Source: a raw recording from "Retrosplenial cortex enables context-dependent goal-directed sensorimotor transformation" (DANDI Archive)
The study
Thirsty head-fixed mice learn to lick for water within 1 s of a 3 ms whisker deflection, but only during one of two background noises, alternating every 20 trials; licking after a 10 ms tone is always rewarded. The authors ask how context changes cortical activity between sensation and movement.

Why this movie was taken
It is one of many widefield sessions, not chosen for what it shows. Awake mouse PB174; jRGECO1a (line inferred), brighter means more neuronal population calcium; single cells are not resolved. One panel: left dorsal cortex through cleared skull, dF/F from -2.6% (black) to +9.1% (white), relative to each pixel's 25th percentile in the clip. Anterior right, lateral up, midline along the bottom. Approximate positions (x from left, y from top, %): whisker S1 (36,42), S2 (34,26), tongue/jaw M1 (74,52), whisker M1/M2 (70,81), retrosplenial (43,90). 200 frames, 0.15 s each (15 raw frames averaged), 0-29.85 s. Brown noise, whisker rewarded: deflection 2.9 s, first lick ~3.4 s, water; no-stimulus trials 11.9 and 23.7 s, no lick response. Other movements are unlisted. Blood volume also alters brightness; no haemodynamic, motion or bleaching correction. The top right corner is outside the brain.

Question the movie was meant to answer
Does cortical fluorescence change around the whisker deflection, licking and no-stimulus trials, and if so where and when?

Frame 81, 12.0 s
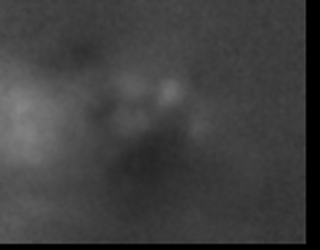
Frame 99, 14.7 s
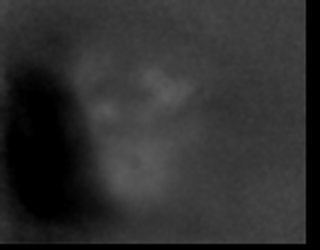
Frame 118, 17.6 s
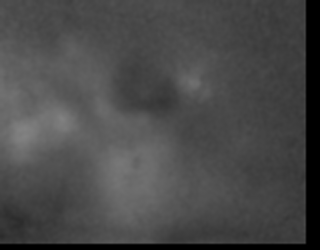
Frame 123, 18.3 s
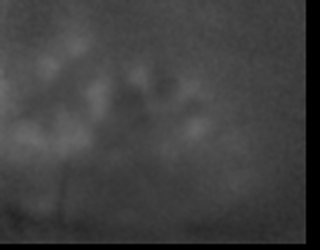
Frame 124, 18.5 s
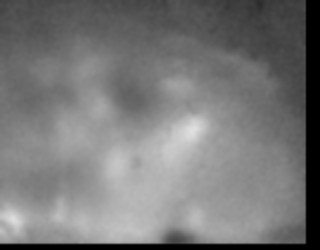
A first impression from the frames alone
Posterior cortex alternates between deep silence and partial recovery on every frame. Frames: the area is at or below -2.6% at 14.7, 15.0, 15.3 and 15.6 s and partly recovers between, with the medial strip dipping in step at 15.0 and 15.3 s. This follows about 2 s of posterior activity and a short body-cortex burst. Alternation on every 0.15 s frame means a cycle near 3.3 Hz, or a faster rhythm folded down; frame averaging would strongly weaken a faster one. Known: 3-5 Hz alpha-like oscillations occur in mouse visual cortex (PMC12894671). Inference: synchronized up and down cycling, perhaps at a drop in arousal or visual drive.

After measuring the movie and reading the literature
Three rapid dimmings of the back cortex
In one of six recordings, for about one second between trials, the back (probably visual) part of an awake mouse's cortex dimmed and partly recovered three times in a row, about three times per second, which looks like a known slow rhythm of mouse visual cortex but was not shown to be that rhythm.

The tests that would decide the cause could not be run: raw 100 Hz spectra, pupil or face traces, field potential, or a blood-sensitive channel in this mouse. What follows is one event, seen in full in one of six clips.

Between 14.7 and 15.6 s, with no stimulus or lick listed, the back of the imaged hemisphere dims sharply, partly recovers and dims again. It is a large, smooth patch, dark at frames 99, 101, 103 and, weakly, 105. Its mean swings by about 2% between successive frames. The core reaches the display floor, but rim pixels that never clip alternate too. Within the patch 87% of pixels reverse on every step, against 0% in motor cortex. A medial strip follows the first three dips but not the fourth; the retrosplenial region hardly takes part. So the first reader's observation stands, as three cycles and a ragged end. 'Silence' is not measured, because zero is only the 25th percentile of this clip.

Averaging cannot make a slow signal alternate, but it can fold a rhythm near 10 Hz to this rate. With averaging modelled, 2.9-3.7 Hz or 9.6-10.4 Hz fit and 5 Hz does not. Lamp flicker, motion and repeated frames are unlikely. Of one calcium-insensitive clip, none of its windows passes the strict detector, although it alternates weakly and has three small sharp dips.

Shuffling this clip's own frame-to-frame changes never reproduced the event in 2000 tries. Other results count against a recurring rhythm. None of five other clips shows three even dips. Mouse PB188 has one large rebound between drops and a separate sequence with uneven spacing; the second event in the main clip is also a single rebound, within chance. Most clips exceed phase-randomised surrogates, including the control, so that test is weak evidence. I first counted the PB188 and later main-clip events as repeats and withdraw that.

My best explanation, at about 55%, is a brief bout of the slow rhythm known in mouse visual cortex. Irregular dips that happened to alternate are the main rival, at about 28%. The nearest opened paper, PMC12894671, shows voltage bouts near 5 Hz in visual and retrosplenial cortex; PMC7758730 shows 3-6 Hz widefield calcium power that tracks spiking and rises with disengagement. The link to arousal or visual drive is untested. Keyword searches of the source paper found no report of it. What is left as new is a single example in a whisker and tone licking task.

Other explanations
1) Irregular large posterior dips that fell on alternate frames once: about 28%. For: the other sequences (PB188 f163-168, main f179-185) are irregular; isolated dips occur in every calcium clip; sharp trough spacing of 3 frames or fewer is only modestly above chance (main 2 observed against 0.29 expected, p=0.021, and those two come from this event; PB188 2 against 0.45, p=0.069); six clips were searched, and the event was picked by eye. Against: 0 of 2000 shuffles of the clip's own changes. 2) Alias of a neural rhythm near 10 Hz: about 8%. Fits nearly as well (R2 0.94), implied raw amplitude about 4%. 3) Heartbeat or blood: about 4%. 10 Hz is within mouse heart rates and nothing was corrected; against: brief, posterior-only and large. The tdTomato control (1 clip, another mouse) has 3 sharp posterior troughs (f28, 142, 146) and an alternation that exceeds its own phase-randomised surrogates (0.39%), so non-calcium signals can alternate weakly; it never passes the strict detector (maximum 0.18%). 4) Motion, shading, lamp flicker or file artefact: about 3%. Outside-brain alternation 0.02, fine texture at the brain edge unchanged, no duplicated frames. 5) Focal epileptiform discharge: about 2%, untestable without LFP.

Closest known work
Nearest opened: PMC12894671 (White et al. 2026; opened by passages): widefield voltage imaging, bouts near 5 Hz in V1 and retrosplenial cortex of awake mice, spontaneous and visually evoked. Same: short, area-wide, posterior with medial participation. Differs: voltage, 5 Hz rather than about 3.3 Hz, haemodynamic correction, no licking task. PMC7758730 (Jacobs et al. 2020; opened by passages): widefield GCaMP 3-6 Hz power, higher before misses, related to spiking, includes an auditory task. Same: calcium, similar band. Differs: power statistics, described as global; no bout maps in the passages read. Could not be opened: PMC8815448 and PMC5444194 (known here from titles cited in PMC12894671). Abstract only: PMC8018737 (5 Hz oscillations in V1 after visual familiarity) and PMC9376099 (3-6 Hz feedback waves flowing caudally). Left as new: only one example, seen in calcium in a whisker/auditory licking task.

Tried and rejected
Rejected as causes: duplicated frames; global illumination flicker; image motion; display clipping (unclipped rim alternates); classic 5 Hz. Processing: averaging 15 frames cannot create alternation from a slow signal, but it can fold a rhythm near 10 Hz to this rate, weakens anything faster than about 3 Hz, and puts 3.33 Hz exactly at the sampling limit; subtracting a fixed 25th percentile shifts the level only; the 30 s excerpt limits counts. Withdrawn from my first version: that PB188 f10-17 and main f181-186 are repeats of the alternation; a check shows single rebounds. Against my reading: PB188's amplitude is above its heavy-tailed null (P=0.0055) but 47% of its shuffles have some window above 0.5%; five of six clips, including tdTomato, exceed their own phase-randomised surrogates, so that test alone does not show a rhythm. Not possible: raw-rate spectra, propagation direction, behaviour.

